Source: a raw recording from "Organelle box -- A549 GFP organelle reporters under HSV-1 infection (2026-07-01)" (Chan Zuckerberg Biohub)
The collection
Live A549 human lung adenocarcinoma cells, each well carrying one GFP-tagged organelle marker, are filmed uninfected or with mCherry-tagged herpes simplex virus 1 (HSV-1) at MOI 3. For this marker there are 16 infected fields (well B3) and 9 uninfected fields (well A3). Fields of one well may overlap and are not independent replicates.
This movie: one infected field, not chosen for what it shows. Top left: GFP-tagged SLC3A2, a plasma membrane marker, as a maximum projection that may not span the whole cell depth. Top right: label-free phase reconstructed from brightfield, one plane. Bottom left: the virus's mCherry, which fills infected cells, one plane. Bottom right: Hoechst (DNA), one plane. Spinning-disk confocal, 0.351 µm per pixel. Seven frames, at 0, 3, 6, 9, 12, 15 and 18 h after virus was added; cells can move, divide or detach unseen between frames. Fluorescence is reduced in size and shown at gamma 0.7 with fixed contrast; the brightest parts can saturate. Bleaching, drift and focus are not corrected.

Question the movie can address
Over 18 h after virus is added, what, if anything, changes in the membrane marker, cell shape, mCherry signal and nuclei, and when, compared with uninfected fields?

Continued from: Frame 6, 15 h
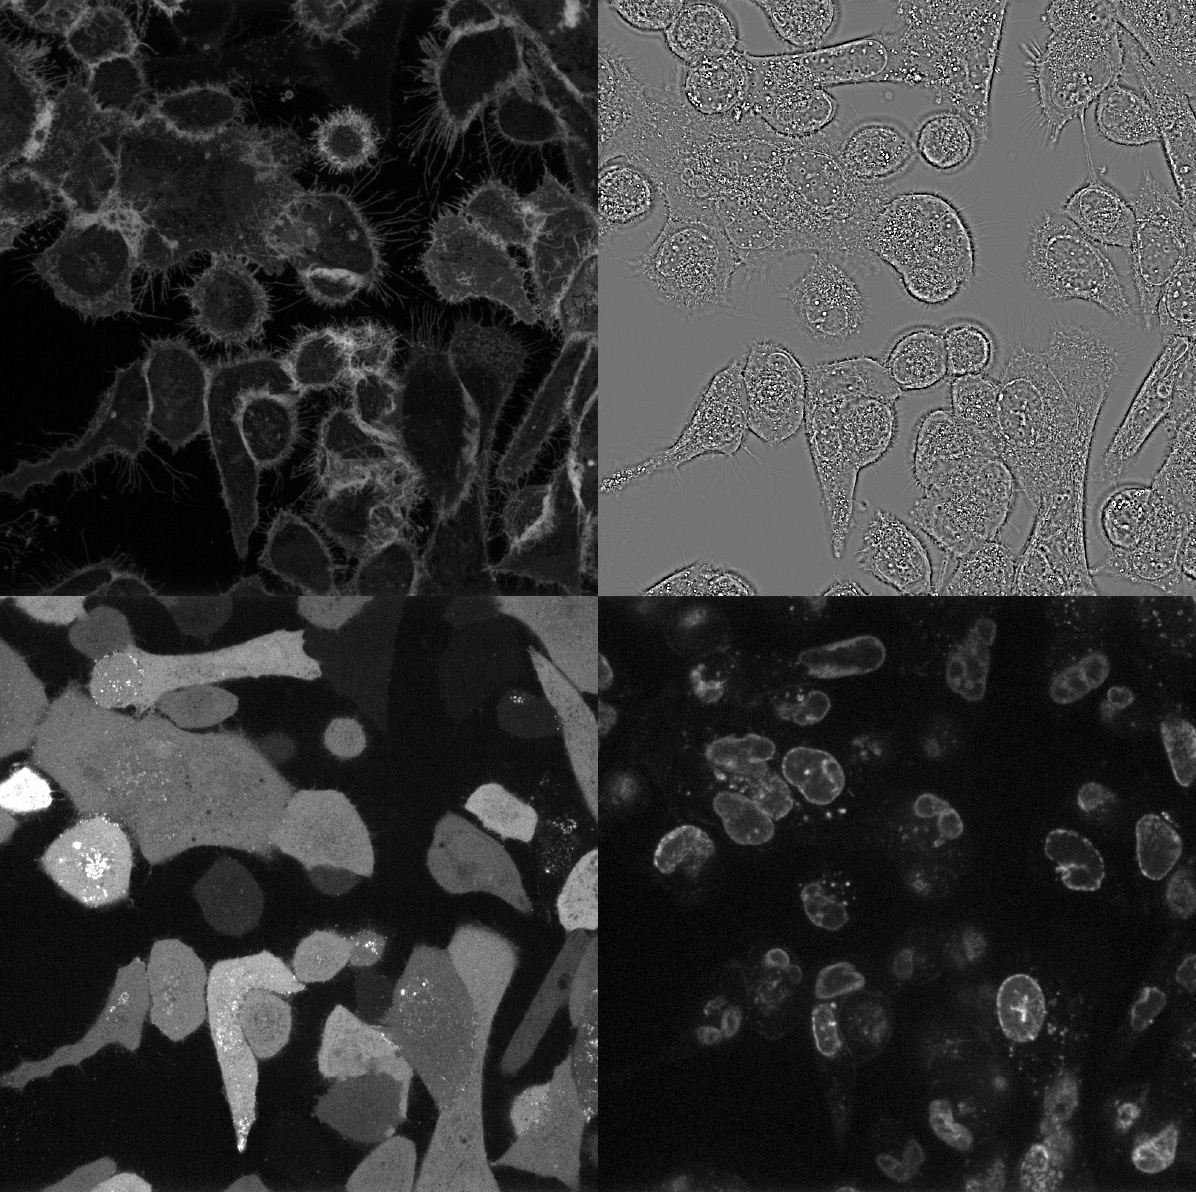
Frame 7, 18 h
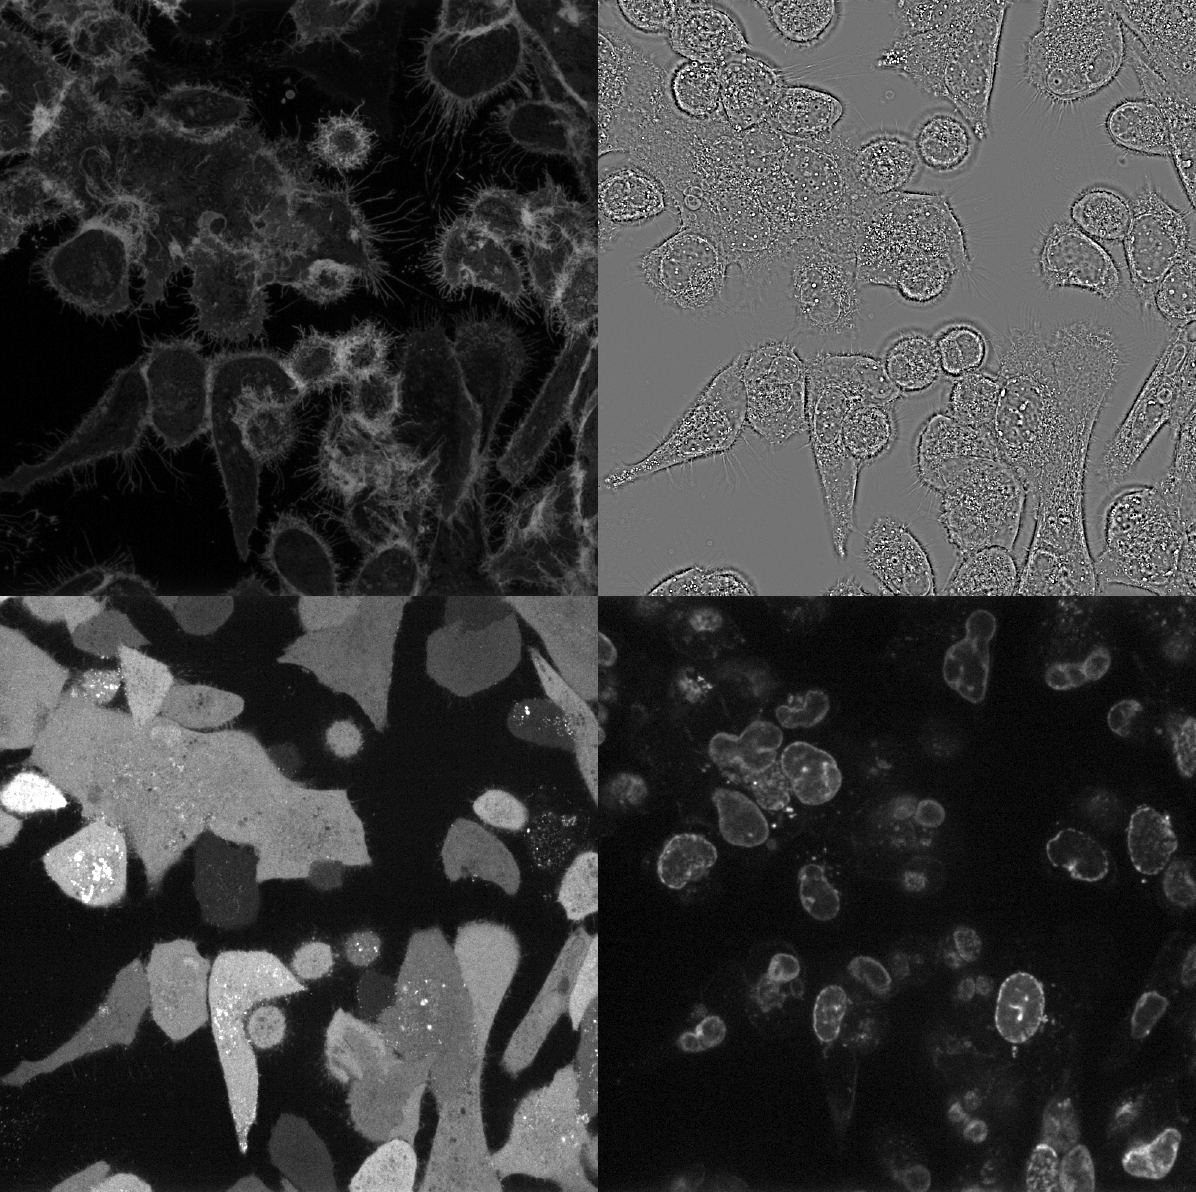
The syncytium has very probably taken in another cell. At 15 h the rounded, bean-shaped neighbour had its own SLC3A2 outline and brighter mCherry; now that border is gone, mCherry is continuous, and the neighbour has flattened, perhaps because merging removed its separate cortex. Curled SLC3A2 ridges nearby could be surplus membrane. Two dim cells touching the syncytium keep sharp mCherry borders, so contact alone is not enough for mixing.

Fast brightening alone does not prove fusion: two nearly dark spread cells higher up rose roughly ninefold in mCherry in 3 h. Both already had clear-patched, rimmed nuclei at 15 h, so their own late expression is a plausible source. The elongated cell touching one has contracted to a compact body, so cytoplasmic transfer there remains possible.

The star-shaped puncta have dispersed into coarser clusters, so that gathering was transient. Chromatin rims persist, and some rounded cells have shrunk. Reporter now covers about nine-tenths of the cell area, yet infection has not caused general lysis by 18 h. SLC3A2 remains at the surface at about a third of its starting total, while uninfected fields have gained signal. Those fields are almost fully covered by spread cells with textured nuclei and no mCherry, against about 73% cover here, so the broad rounding, SLC3A2 dimming and nuclear rims all belong to the infected well.

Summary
HSV-1 takes over A549 nuclei for viral gene expression and DNA replication, and this infected sheet comes apart as it does so; mCherry reports expression and SLC3A2 outlines the surface. At 0 and 3 h, cells formed a mostly spread, moving sheet without visible mCherry, apart from a possible trace in one round cell at 3 h. By 6 h two cells were clearly positive, and a larger group had rounded or retracted with little or no visible reporter. By 9 h mCherry filled about a quarter of the cell area, gaps had widened and SLC3A2-coated retraction fibres crossed them. Some nuclei showed chromatin rims, which became clearer and more common through 18 h and fit replication compartments displacing host chromatin [PMC6832731]. From 12 to 18 h mCherry rose strongly but unequally, reaching about nine-tenths of the cell area. Some rounded cells respread while others compacted. A large multinucleate cell very probably fused with neighbours between 12 and 15 h and again between 15 and 18 h. General lysis was not evident.

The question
Largely yes, with one infected well set against one uninfected well. In three uninfected fields mCherry stays dark, cells keep spreading and dividing until they cover about 87–99% of the field, round cells are few, and nuclei stay textured. In this field cover falls from about 90% to 73%, mostly between 3 and 9 h, and a second measured infected field retracts over the same hours. SLC3A2 stays at the surface but dims: total signal falls by almost two-thirds, mostly between 3 and 9 h, and typical brightness over cells halves, while uninfected totals rise by about 30–70%. Bleaching therefore does not explain it; spread cells dim too, so rounding beyond the projection is not the whole cause, and reduced host protein synthesis is possible. Hoechst also falls further here (about 57%, mostly by 6 h) than in uninfected nuclei (about 23–39% by 18 h), though nuclei lifting out of the plane contribute. The order is retraction and SLC3A2 dimming at 3–6 h with the first clear mCherry at 6 h, rims and widespread mCherry at 9 h, and probable fusion at 12–18 h. The mechanism linking infection to rounding is not shown.

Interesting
1. Selective fusion. The syncytium very probably absorbed neighbours: an eightfold mCherry step across one border vanished within 3 h. Yet dim cells touching it kept sharp borders, and many touching cells in two other infected fields also stayed distinct. Fusion may require enough viral glycoprotein or a permissive contact. Confidence is high for mixing, low for mechanism. Mix differently labelled cells, image every few minutes, and block gB or gH/gL.

2. Rounding at or before the first reporter, and reversible. The pair at the gap rounded with at most a trace of mCherry, then respread as it brightened. Uninfected sheets do not retract this way, so infection is the likely cause. Loss of adhesion gene expression, known from HSV-1-infected fibroblasts [PMC7925104], is one candidate. The exact order is uncertain, because weak reporter can precede visible signal. Track single cells in mock, UV-inactivated and live virus with a more sensitive reporter.

3. Puncta with little diffuse mCherry. One spread cell carries scattered puncta over a nearly dark cytoplasm, faint at 9 h and denser from 12 to 18 h, as its nucleus becomes rimmed. It may have taken up neighbours' mCherry debris, or be infected with weak or degraded reporter. The mCherry puncta do not match its Hoechst puncta. Assignment to that cell is moderately sure, the explanation is open. Stain for ICP4, ICP8, capsids and LAMP1, with z-stacks.

